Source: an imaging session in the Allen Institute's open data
# A visual area that answers when a small, distant patch of dots disappears

In this mouse, one part of the visual cortex responded more strongly to the end of a stimulus than to the stimulus itself. When a small patch of moving dots vanished, a minority of excitatory cells in the rostrolateral area (RL) fired hard enough to double its summed activity. When a whole screen of the same dots vanished, that activity halved. The patch lay about 40 degrees from the part of the scene that this piece of RL normally watches, although stray light may have bridged the distance.

A second surprise came from the cortex's own dynamics. While the mouse sat still, a screenful of dots set four visual areas ringing together at about four cycles a second. When it ran, the ringing was gone. By comparison, few cells cared whether the patch moved with its background or against it, though few were looking straight at it.

## The circuit and the experiment

The primary visual cortex (V1) of the mouse feeds a ring of smaller areas, each with its own partial map of the scene. Three of them, the anterolateral (AL), rostrolateral (RL) and anteromedial (AM) areas, belong to the dorsal stream, which is associated with motion and visually guided action. Other work shows that coherent motion drives all of these areas, V1 included, and that the lower visual field is favoured (Sit and Goard, 2020). Such a system has to separate the motion of a small object from the motion of the whole scene.

The animal was a six-month-old male whose excitatory neurons made the calcium indicator GCaMP6f. It was head-fixed, free to run on a disc, and had no task. Two-photon imaging followed layer 2/3 of all four areas for 69 minutes, at depths near 120 and 220 micrometres and 9.5 frames a second. There were 431 cell bodies: 119 in V1, 124 in AL, 122 in RL and 66 in AM. "Activity" below means firing inferred from calcium. "Neuropil" is the mesh of axons and dendrites between the cell bodies, and some of its glow leaks into their signals.

After receptive field mapping, drifting gratings and two minutes each of grey and black screen, the mouse saw 2,024 one-second displays of moving dots on black, half a second apart. In 396, the dots filled only a central patch roughly 25 degrees wide. In the other 1,628, here called wide-field, they filled the screen, either as one sheet or with the patch moving differently from its surround. The share of dots moving together, their coherence, was 100%, 60% or occasionally zero. The mouse ran on 20% of trials.

The patch was off-centre for most of these cells. Of 161 with a clear receptive field, only 11 had its centre inside the patch. The median distance from the middle of the patch was 19 degrees in V1, 30 in AL, 33 in AM and 42 in RL. The session therefore mostly shows how cortex treats an object at or beyond the edge of its receptive fields.

## 1. RL signals the end of the patch

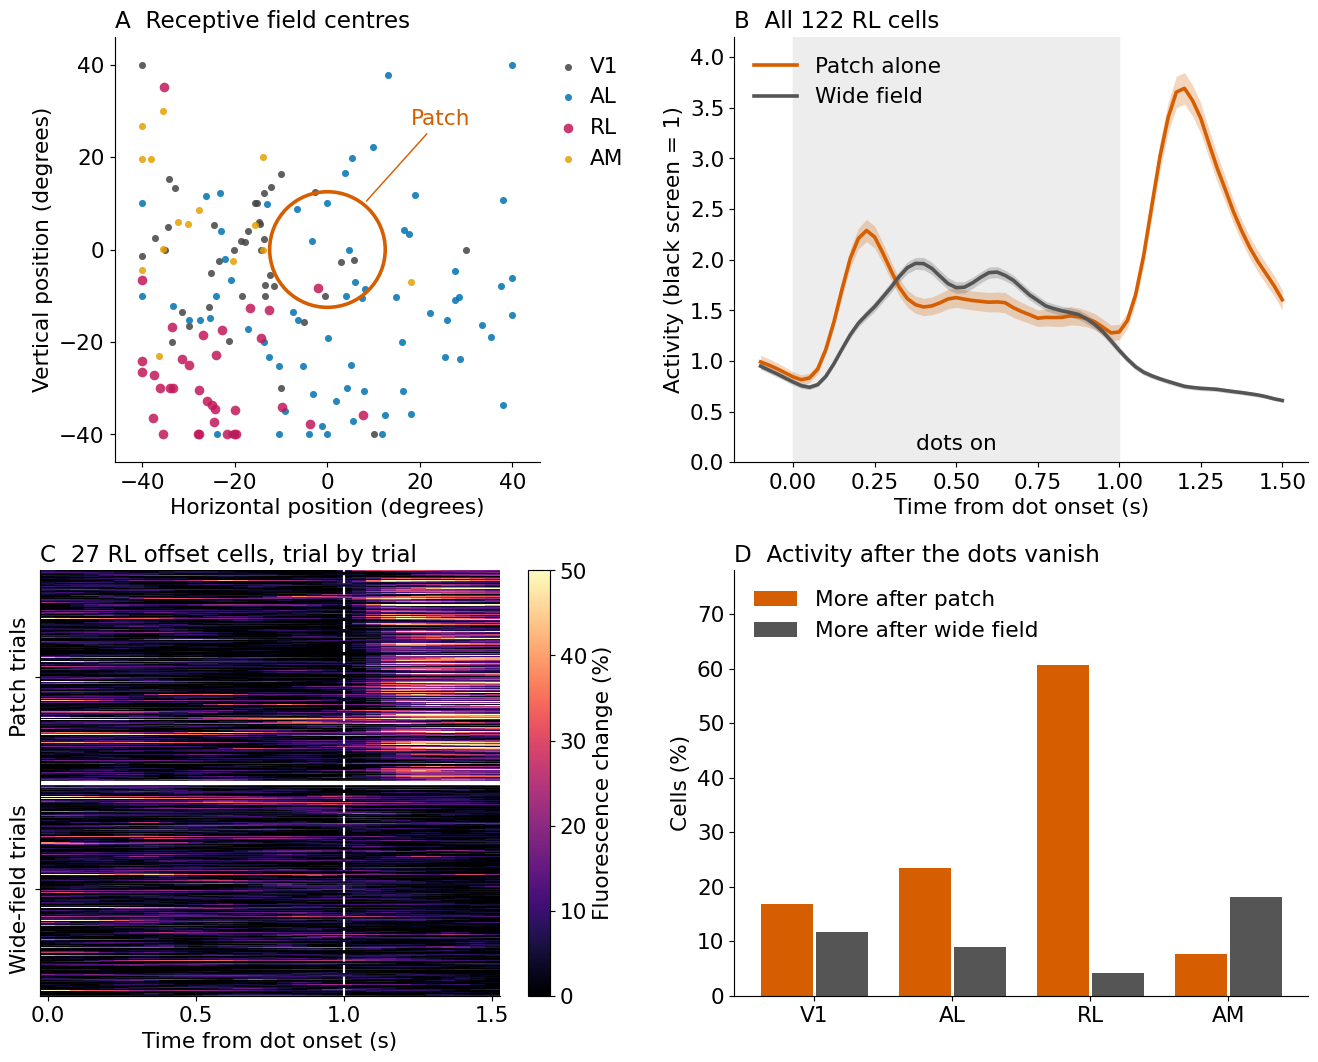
RL's receptive fields clustered in a lower corner of the mapped region (panel A). Even so, its cells were as active on average during the patch as during the wide field. The two responses parted when the dots went off (B). After the patch, activity climbed to a peak about 0.2 seconds later. Over the dark gap it averaged 2.8 times the level on a steady black screen. After the wide field it sank to 0.7 times that level, a difference of 3.9-fold (95% interval 3.6 to 4.3). The corresponding ratio was 0.9 in V1 and 0.6 in both AL and AM.

Of the 122 RL cells, 74 were more active after the patch and only 5 after the wide field (D). Twenty-seven of the 74 produced a true offset response, rising above their own level during the stimulus, and as a group they did so trial after trial (C). V1 and AL each had seven such cells, and AM had two. The largest offset response of all came from a V1 cell whose field lay on the patch, so RL stood out for the number and remoteness of its offset cells.

Five cells supplied half of RL's signal. Without the ten strongest a twofold difference remained, but mostly as a dip after the wide field: the rise after the patch shrank to about 15%. The difference was present at both depths, 5.5-fold in the upper plane and 3.0-fold in the lower.

The signal did not depend on the direction the dots had taken, and it was just as strong after incoherent motion. It was 4.6-fold in the still mouse, 2.5-fold during running and 4.5-fold when the eye was steadiest. The pupil widened on the darker patch trials, but trials with similar pupil sizes still gave 3.8-fold. The effect held in every quarter of the dot sequence. Offset cells brightened by 7.8% and their surrounding neuropil by 2.9%, so the cells were not merely borrowing its glow.

Nor was this a general response to darkening or to endings. RL activity fell by half when gratings ended. The single switch from a grey to a black screen raised V1 activity ninefold and RL activity only 1.4-fold. The separation was not absolute, however: 16 RL cells did rise after the wide field.

The mechanism is a guess. RL may receive weak excitation from far outside its mapped fields, together with inhibition that grows with stimulus size. A small stimulus would leave a rebound when it ended, while a large one would leave enough lingering inhibition to cancel it. The dip below baseline after the wide field fits this. The superior colliculus is a tempting source, but its known influence falls mainly on lateral visual areas, and its role in RL is unsettled (Brenner and colleagues, 2023).

One plainer explanation survives. On a black screen, light from the patch could scatter or reflect into RL's part of the visual field, and the cells might be reporting the loss of that faint glow. Small gratings flashed at the same place on a grey screen did not excite them. Only five of the 27 offset cells had clear fields of their own, four of them 45 to 50 degrees from the patch. The selectivity is firm, but whether its long reach is neural or optical remains open.

## 2. A surround suppresses patch cells whichever way it moves

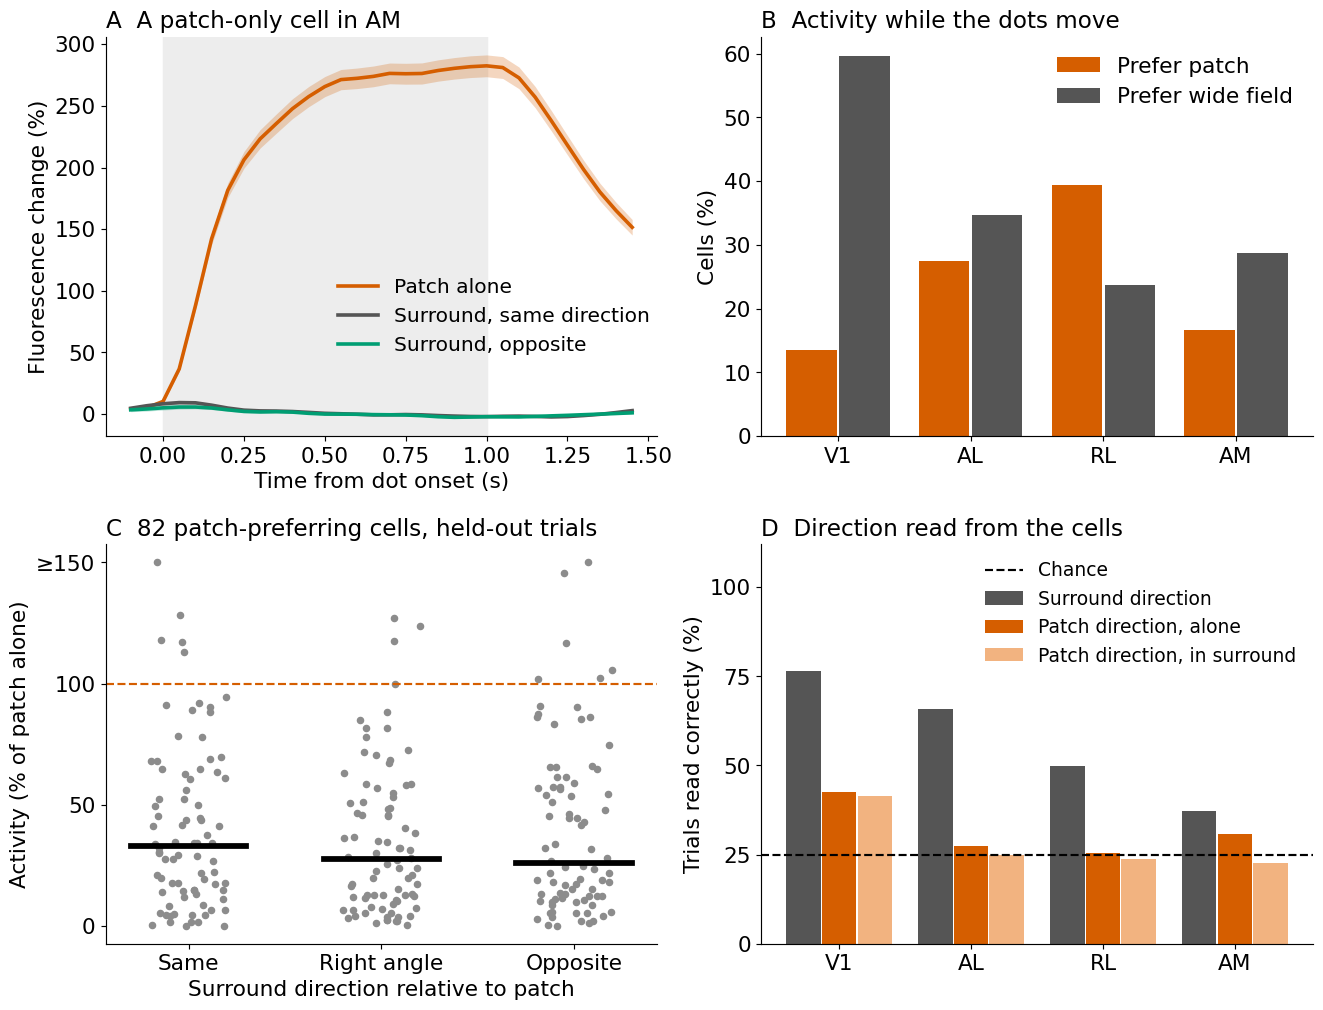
While the dots were moving, 109 cells (25%) preferred the patch alone and 162 (38%) preferred the wide field. V1 leaned heavily towards the wide field, by 71 cells to 16, whereas RL leaned towards the patch, by 48 to 29 (B). In V1 and AL, the patch-preferring cells had receptive fields closer to the patch, a median of 18 degrees against 26.

Some preferences were nearly absolute. One AM cell gave a sharp calcium transient on 93% of patch trials and 1% of wide-field trials (A), although the wide field contained the same moving dots in the same place. This one cell supplied two-thirds of all the activity recorded in AM during the patch.

A detector of object motion should escape suppression when the background moves the other way. As a group, these cells did not. Among 82 patch-preferring cells, chosen on half the trials and measured on the rest, a surround moving in the same direction cut activity to a median 33% of its patch-alone level. A surround at right angles left 28%, and an opposing one left 26% (C). About half were RL cells, whose own fields lay under the surround, so theirs was not classical surround suppression. But the dozen with fields on or beside the patch behaved alike, keeping about a fifth of their activity whatever the direction.

Across all cells, opposing motion evoked 0.97 times the activity of uniform motion (interval 0.90 to 1.05). V1 was 18% less active, or 14% allowing for running. Only two cells were reliably more active for opposing motion, and three were less so. The clearest were V1 cells with fields on or near the patch, so a better-centred patch might have revealed more.

Near the patch, the probable mechanism is inhibition pooled over a wide region and over all directions. Somatostatin interneurons are known to prefer large stimuli and to contribute to surround suppression in mouse V1 (Adesnik and colleagues, 2012). Since the wide field was also much brighter overall, gain control in the retina or thalamus could supply part of the effect.

## 3. V1 carries direction best

The direction of wide-field motion mattered to 63% of V1 cells, 48% in AL, 27% in AM and 24% in RL. Among these 181 cells, downward motion was the commonest preference (64 cells) and upward the rarest (29).

The whole population identified which of four directions the surround had taken on 84% of held-out trials, against 25% by chance. Accuracy was 93% at full coherence and 77% at 60% coherence. V1 alone reached 76%, AL 66%, RL 50% and AM 37% (panel D above), and this order survived equalising the numbers of cells. The eye drifted slightly with the dots, but accuracy was still 79% on the trials where it moved least.

Only V1 carried readable information about the direction of the patch: 43% correct for the patch alone and 41% inside a surround. The other areas were indistinguishable from chance, even though many of their cells responded to it. RL thus registered that a patch had come and gone without revealing where its dots were heading.

V1's advantage for the patch probably reflects its nearer receptive fields. Its advantage for the wide field is less expected, given the dorsal areas' association with motion. Only one dot speed was used and AM's signals were weak, so this is not a general ranking of the areas.

## 4. The resting cortex rings at four cycles a second

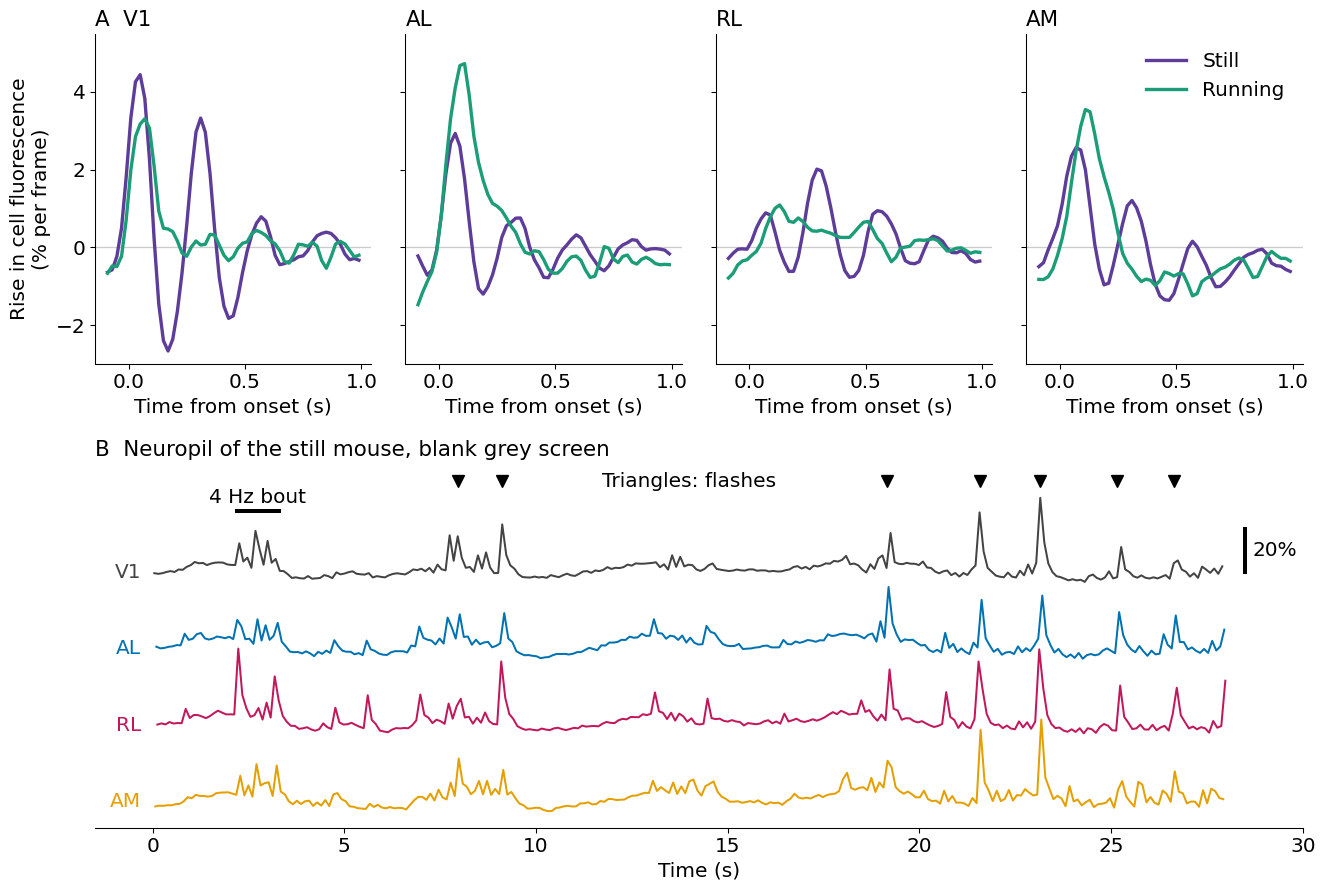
In the still mouse, the abrupt onset of the wide field set off a series of pulses (A), in neuropil and cell bodies alike. Fluorescence in V1 rose fastest at about 0.05, 0.31, 0.57 and 0.83 seconds after onset, each pulse smaller than the last. The other three areas kept the same beat to within a few hundredths of a second. In RL the second pulse was larger than the first.

The rhythm tracked the animal's state. In V1, the second pulse stood 6.5 percentage points above the neighbouring troughs when the mouse was still with a small pupil. It was 3.9 points when the mouse was still with a large pupil, and 0.1 during running. The patch alone evoked no comparable second pulse.

The beat appears to come from the brain itself. Incoherent dots evoked it as well as coherent ones, and the identical display failed to evoke it during running. Short bouts also arose on blank screens (B), where the neuropil showed a weak preference for about four cycles a second, barely detectable in RL. The rhythm reached the cells' output too. In V1, large calcium transients began more than twice as often on the second beat as in the troughs on either side, even with the neuropil's glow removed. In AM the largest transients did not follow it.

Visually evoked oscillations of 3 to 5 cycles a second are known in the membrane potential of mouse V1 neurons, where they reduce responsiveness (Einstein and colleagues, 2017). Similar oscillations grow with stimulus familiarity over days (Gao and colleagues, 2021). Those studies describe oscillations that persist in aroused or moving mice, whereas here running abolished the stimulus-locked rhythm. It did not build within the session, being strongest in the first quarter of the dot sequence. One possible mechanism is a loop between thalamus and cortex in which a synchronous volley triggers inhibition, followed by a rebound a quarter of a second later. Arousal would depolarise the thalamic cells and prevent that rebound. The thalamus was not recorded.

## 5. Brief flashes light up all four areas, only at rest

The resting cortex also produced isolated flashes (triangles in panel B above), in which the neuropil of all four areas brightened by 14 to 18% for about 0.16 seconds. There were 253 large ones. In the still mouse they came about ten times a minute on blank screens and four times a minute during the dots. None occurred in 637 seconds of running, when about 49 would have been expected at the resting rate.

Flashes were unrelated to blinks and favoured moments when the pupil was small. They drove almost no extra bursts in these cells. With the neuropil's glow removed, 1.0% of cells had a sharp transient around a flash, against 0.9% at other times. They probably represent a widespread volley of synaptic input, with few spikes per cell.

They may not be normal. Brief, widespread epileptiform events occur in some mice carrying this indicator transgene, including one of five animals of this same genotype in a published survey, although they usually spare visual cortex (Steinmetz and colleagues, 2017). Calcium alone cannot distinguish such events from unusually strong resting synchrony, and the same caution applies to the strength of the ringing. The flashes do not explain RL's offset response. They accompanied only 2% of patch endings, and the fourfold difference remained without those trials.

## 6. Running lifts V1 but has mixed effects in the higher areas

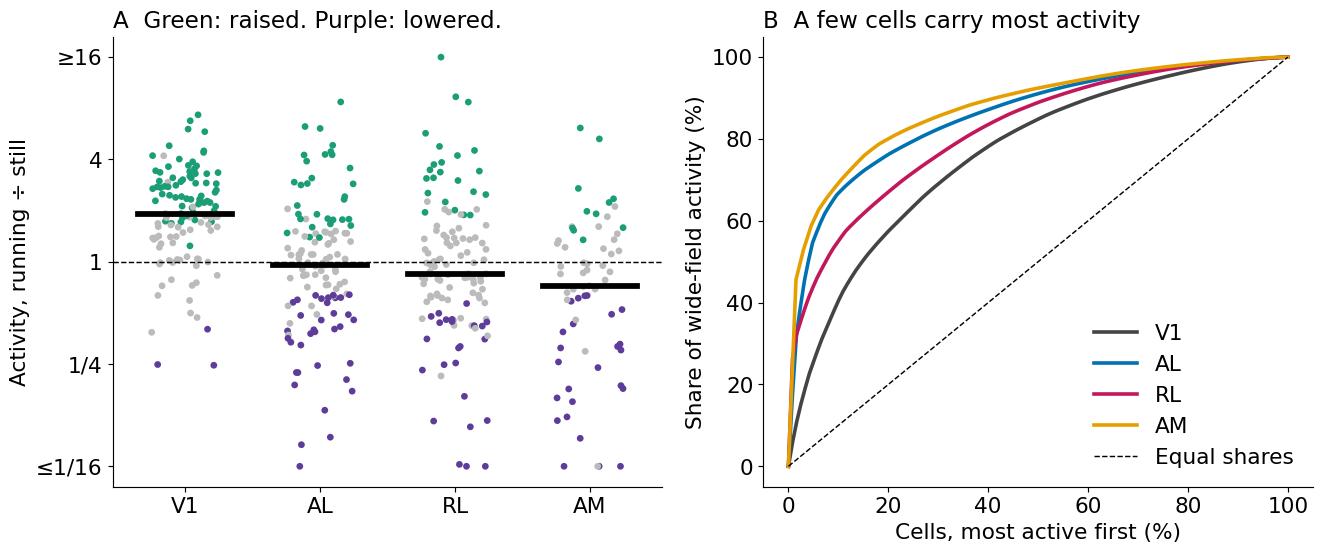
Running nearly doubled the median V1 cell's activity during wide-field motion. It reliably raised 65 V1 cells and lowered just 3 (A). V1's gain was still 2.1-fold between running and still trials with similar pupil sizes, so extra light entering the eye is an unlikely cause.

In the higher areas, running raised 31 cells and lowered 35 in AL, raised 23 and lowered 24 in RL, and raised 11 and lowered 25 in AM. Their median cells ran at 0.96, 0.85 and 0.72 times their resting activity, and the loss of flashes explains little of that fall. AL's declines are doubtful, because those cells dimmed below their baseline during running, which can mimic lost firing. Counting only distinct calcium transients, running raised 29 AL cells and lowered 5, while RL (24 and 15) and AM (11 and 9) stayed divided. AL's summed activity grew 1.6-fold. The population as a whole became more informative, identifying surround direction on 89% of running trials and 74% of an equal number of still trials.

In V1, running is known to activate VIP interneurons, which release excitatory cells from inhibition (Fu and colleagues, 2014). That mechanism would fit V1's nearly one-sided gain. A guess for RL and AM is that running also recruits inhibition, which outweighs this release in some cells.

## 7. Strong responses are rare, and neighbours are barely alike

On an average wide-field trial, only about 4% of cells gave a sharp calcium transient. The median cell produced 0.9 such transients a minute. These were large events, typically a 170% rise in fluorescence, with the middle 80% spanning 60 to 500%. They probably reflect bursts, and single spikes would mostly be missed. Even a direction-tuned cell typically produced one on only 5% of fully coherent trials in its best direction.

The busiest tenth of cells supplied 41% of wide-field activity in V1, 55% in RL, 66% in AL and 70% in AM (panel B above). That tenth reported direction about as well as all the other cells together, 74% correct against 78%.

Proximity counted for little. In the still mouse, trial-to-trial fluctuations correlated at 0.044 between cells 15 to 50 micrometres apart, 0.031 beyond 200 micrometres and 0.017 between areas. Half or more of this was shared with the neuropil and may be borrowed glow. Among tuned cells, direction tuning was no more alike in near neighbours than in distant pairs, with correlations of 0.03 and 0.04, although these cells matched themselves at 0.86 across separate trials. Direction preferences were thus intermingled at this scale. The likely arrangement is a broadly shared input that sets the timing, with each cell's own connections and threshold deciding whether it fires strongly.

## What this session adds

In this one mouse, with one small field of view per area, V1 gave the clearest report of direction, while a group of RL cells marked the disappearance of a small stimulus and ignored its direction. Area and visual field position are entangled here, so RL's behaviour could belong to any cortex that looks well away from an isolated bright object. Moving the patch across the screen, and showing it on grey, would tell whether RL has a far-reaching signal for vanishing objects or a keen sensitivity to faint light going out.

